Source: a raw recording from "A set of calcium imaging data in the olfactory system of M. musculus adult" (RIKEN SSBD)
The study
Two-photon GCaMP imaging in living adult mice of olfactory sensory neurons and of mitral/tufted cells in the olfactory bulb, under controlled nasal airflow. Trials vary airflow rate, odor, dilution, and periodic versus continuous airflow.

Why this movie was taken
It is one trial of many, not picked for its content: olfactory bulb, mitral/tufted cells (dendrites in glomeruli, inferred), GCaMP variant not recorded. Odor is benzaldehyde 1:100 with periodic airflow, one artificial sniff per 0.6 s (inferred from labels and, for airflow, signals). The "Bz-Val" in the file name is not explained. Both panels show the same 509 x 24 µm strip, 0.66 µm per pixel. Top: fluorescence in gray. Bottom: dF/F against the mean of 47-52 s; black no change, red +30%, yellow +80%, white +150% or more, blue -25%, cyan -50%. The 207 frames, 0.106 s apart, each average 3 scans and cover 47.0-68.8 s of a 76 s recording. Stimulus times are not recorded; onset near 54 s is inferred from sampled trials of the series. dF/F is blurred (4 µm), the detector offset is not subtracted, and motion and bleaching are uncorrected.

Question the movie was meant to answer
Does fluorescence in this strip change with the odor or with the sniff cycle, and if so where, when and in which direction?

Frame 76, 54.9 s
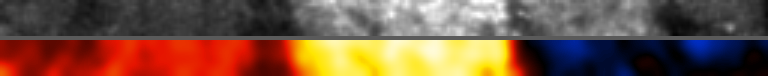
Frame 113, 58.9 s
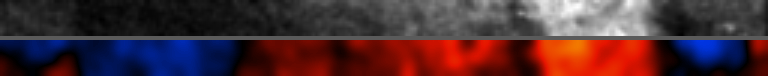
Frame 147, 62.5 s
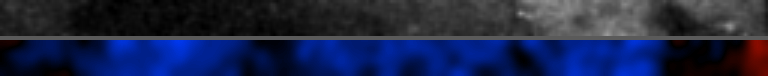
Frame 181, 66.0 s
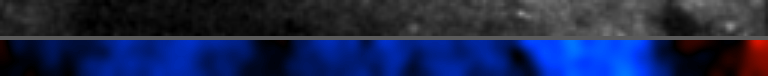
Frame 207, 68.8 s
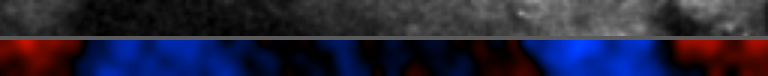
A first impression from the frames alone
Odor reverses the sniff order of neighboring glomeruli, and the order returns after odor. Seen in the every-frame record described in the notes: before odor the middle leads the main patch by about 0.1 s, during odor it peaks about 0.1 s after it, and after 61 s it leads again by about 0.15-0.17 s. The far end shifts earlier while the main patch shifts later, so this is not one common delay. Known: onset timing of glutamate input varies with glomerulus and odor. Inference: air-driven and odor-driven activation of the same glomerulus may have separate latencies, so odor could be carried by a reversible change in firing order as well as by amplitude.

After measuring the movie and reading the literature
Odor flips one glomerulus patch's sniff timing
In one recording from one mouse, a patch of olfactory-bulb nerve-cell dendrites that normally brightens before its neighbor in each artificial sniff brightens after it during benzaldehyde and before it again afterwards, which fits a published rule that odors shift sniff timing.

What cannot be tested comes first: there is no airflow trace, clean-air-only trial, second odor or repeat, so this is one trial.

Within it the observation holds. The strip crosses patches of mitral/tufted dendrites, and most brighten once per artificial sniff. The middle patch peaks before the main patch in 12 of 12 cycles before benzaldehyde, 0 of 7 during it and 11 of 11 after (midR; 11/12, 0/7, 10/11 for midL). The mean gaps are -0.08, +0.08 and -0.17 s, stable under eight detrending choices. Peak, trough and steepest rise all reverse, and phase steps at patch borders.

The title needs narrowing. Among six pairs of four patches, three reverse and return, all involving the middle. The far end goes from a tie with the main patch to a lead; main and right stay nearly tied. The two onset cycles do not show the reversal, though the steep rise makes them hard to fit. After odor the order returns, but the gap is twice as wide. I cannot say which patch caused that, because the answer changes with the assumed sniff period.

Artefacts do not explain the reversal. For any clock from 0.5985 to 0.6025 s, odor delays the middle by 0.21-0.28 s and main by 0.04-0.09 s, and advances the far end by 0.07-0.12 s, so one common airflow delay fails. A simulated slow decay barely moves the phase. Slower indicator kinetics are too small for the middle and have the wrong sign for the far end (inference). Three-scan averaging alters lags by at most 0.011 s, and sniff-locked x movement is about 0.07 µm or less. Clipping is limited to frames 76-82. Focus and y motion were not measured.

The interpretation is partly supported. Seen: relative sniff timing changes while the odor is on. Untested: a mechanical origin of the clean-air rhythm, separate latencies for air and odor drive, inhibition as the cause, and use of order as a code.

The idea is known. The probable source, Iwata, Kiyonari & Imai 2017, could not be opened; PMC12506969, whose passages I read, says it found airflow-driven, glomerulus-specific oscillations whose phase odors shift. Mitral-cell phase advance during odor is also in print (PMC7378796). Unequal shifts must reverse order in some pairs (inference), so the reversal follows. What may remain is the wider post-odor gap, which needs repeat trials with an airflow record.

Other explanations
1. Slow decay biases phase: simulated decay plus the unshifted rhythm gave midR 0.163-0.191 s (true 0.191) and midL 0.141-0.181 s (true 0.180), against 0.42-0.44 s seen. About 2%.
2. Slower calcium or indicator kinetics: could explain main's 0.04-0.09 s delay. A first-order slowing adds at most a quarter cycle (0.15 s; established), below the middle's 0.21-0.28 s, and cannot advance L. The reversal persists as middle fluorescence nears baseline. Contributor possible; sole cause about 5%.
3. Common airflow timing change: cannot give opposite shifts. An irregular cycle near 60-61 s may be valve closing. Patch-specific effects of a flow change without odor cannot be tested. About 4%.
4. Motion: sniff-locked x movement in main, R and middle is at most 0.31 display px (about 0.07 µm); slow drift at most 0.96 display px (about 0.2 µm); an imposed 3-px shift was recovered exactly. Drift does rise after odor, and focus and y movement were not measured. About 2%.
5. Averaging, projection, display: simulated 3-scan averaging changes lag by at most 0.011 s (SD 0.004). Gray clipping exceeds 5% only in frames 76-82. About 1%.
6. Inhibition or different neurite mix in the middle: mechanisms of the shift, not excluded.

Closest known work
Nearest result, not opened: Iwata et al. 2017 Neuron (no PMC id found), known only through PMC12506969.
Nearest opened: PMC12506969 (passages): reports that odors phase-shift airflow-driven, glomerulus-specific M/T oscillations. Same phenomenon; its own subject is airflow discrimination. Left here: the explicit order reversal of one patch against its neighbors and the wider post-odor gap.
PMC7378796 (opened): putative mitral cells fire earlier during excitatory odor (207 vs 269 ms), putative tufted cells do not (160 vs 150 ms). Patch recordings; advances rather than a delay.
PMC8059884 (passages): glutamate latencies vary by glomerulus and odor over 127 ms; no clean-air versus odor phase in those passages.
PMC12236928 (passages): glomerular latency ranks largely kept across concentrations; not clean air versus odor.
PMC6597857 (passages): diverse M/T latencies with artificial inhalation.
PMC3610170 (passages): sniff-locked M/T signals in clean air; no reversal in those passages.
PMC3027679 (passages): nasal flow reshapes bulbar odor responses in rats.

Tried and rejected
Decay bias: simulated and detrended, rejected. Saturation: confined to frames 76-82. Spatial blending: phase steps at borders. Feature choice: peak, trough and rise agree on reversal. Averaging and x motion: too small; a first motion script failed at a check after its other results printed.
Withdrawn from my first draft: that the wider post-odor gap is mostly due to the middle moving earlier by 0.07 s. It depends on the assumed clock. Also withdrawn: that switching at odor onset takes one to two cycles; onset fits are unreliable.
Not possible: single-scan phase (only 3-scan means supplied), clean-air trials, other odors, y or focus motion. The 12 pre-odor cycles served as null. All ten searches were used.

